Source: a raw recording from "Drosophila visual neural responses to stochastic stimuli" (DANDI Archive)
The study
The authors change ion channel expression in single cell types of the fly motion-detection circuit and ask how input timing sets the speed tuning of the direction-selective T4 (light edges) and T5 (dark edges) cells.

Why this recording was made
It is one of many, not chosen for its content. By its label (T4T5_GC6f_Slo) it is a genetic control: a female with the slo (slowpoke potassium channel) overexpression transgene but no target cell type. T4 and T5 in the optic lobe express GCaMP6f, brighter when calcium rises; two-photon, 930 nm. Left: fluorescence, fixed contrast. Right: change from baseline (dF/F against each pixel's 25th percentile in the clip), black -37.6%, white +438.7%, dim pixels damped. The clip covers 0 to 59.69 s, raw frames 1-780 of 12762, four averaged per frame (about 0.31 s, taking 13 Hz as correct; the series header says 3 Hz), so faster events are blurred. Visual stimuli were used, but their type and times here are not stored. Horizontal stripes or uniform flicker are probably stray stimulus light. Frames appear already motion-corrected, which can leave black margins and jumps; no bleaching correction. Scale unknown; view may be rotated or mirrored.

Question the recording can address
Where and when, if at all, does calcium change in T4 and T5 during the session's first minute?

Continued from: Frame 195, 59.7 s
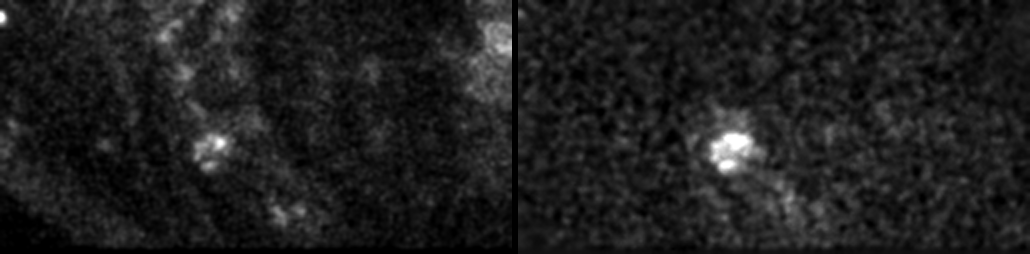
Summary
T4 and T5 neurons compare differently delayed signals from neighbouring points in visual space. From other work, preferred motion depolarises them and admits calcium, T4 answers brightening and T5 darkening edges (PMC5582866), and their axons map visual space in the lobula plate. Here their varicosities rested for much of the minute, interrupted by brief rounds starting near 10.8, 22.8, 33.8, 45.8 and 58.8 s. Within each round neighbouring sites rose one after another, and passed activity upward (first, second and fifth) or downward (third and fourth); strong sites usually lost most of their signal within about a second. Two strips of arbor advanced together in the second, third and fourth rounds. The main landmarks mostly held position, so local calcium entry followed by clearance explains the handovers better than focal movement. Stray stimulus light outside the tissue rose around the first and third rounds, fell around the second and fourth, and was starting to rise at the end; three other control recordings show the same light cycle. Bright and dark edges sweeping alternately over the retinotopic map are the likely drive.

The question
The movie answers much of it. Calcium changes locally and briefly in successive varicosities at 10.8-13.5, 22.8-24.6, 33.8-36.0, 45.8-48.3 and 58.8-59.7 s, and in a few straight neurites beside them. Frames at 35.1, 47.4 and 59.7 s show strong active sites; 20.0 s shows rest. A weaker, broader signal lingered at 0.3-5 s and for about three seconds after the second and fourth rounds; focal change may contribute. The light cycle suggests that T4 dominates the first, third and fifth rounds and T5 the second and fourth, but without stimulus records this is an inference, and lobula plate layers cannot be assigned. Curved neurites at 8.6, 28.9, 32.3, 52.3 and 56.6 s brightened together with the tissue margin, so they are probably at least partly movement. As one control recording, it cannot show how changing slowpoke in a target cell type alters speed tuning.

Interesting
1. The fifth round replayed the first: the same two clusters, in the same order, 0.6 s apart and 48 s later, unlike the rounds between. This points to a fixed set of cells driven by a repeated stimulus. Confidence is moderate to high, though the fifth round is cut off. Test: align many trials to logged stimulus times.

2. In the upper main row, upward and downward rounds used adjacent parallel strands, as neighbouring layers with opposite preferences would. Two sites in the neighbouring strip, however, responded in both directions. Confidence is moderate. Test: map direction and contrast tuning per varicosity, with layer labelling.

3. The order of parallel neurites reversed with direction: the lower led the upper in the second round (23.1-24.0 s) and followed it in the fourth (47.1-47.7 s). Fibres away from the terminals may therefore carry the same retinotopic timing. Confidence is moderate, since the upper segments may not be one fibre. Test: faster volumetric imaging with sparse labelling.

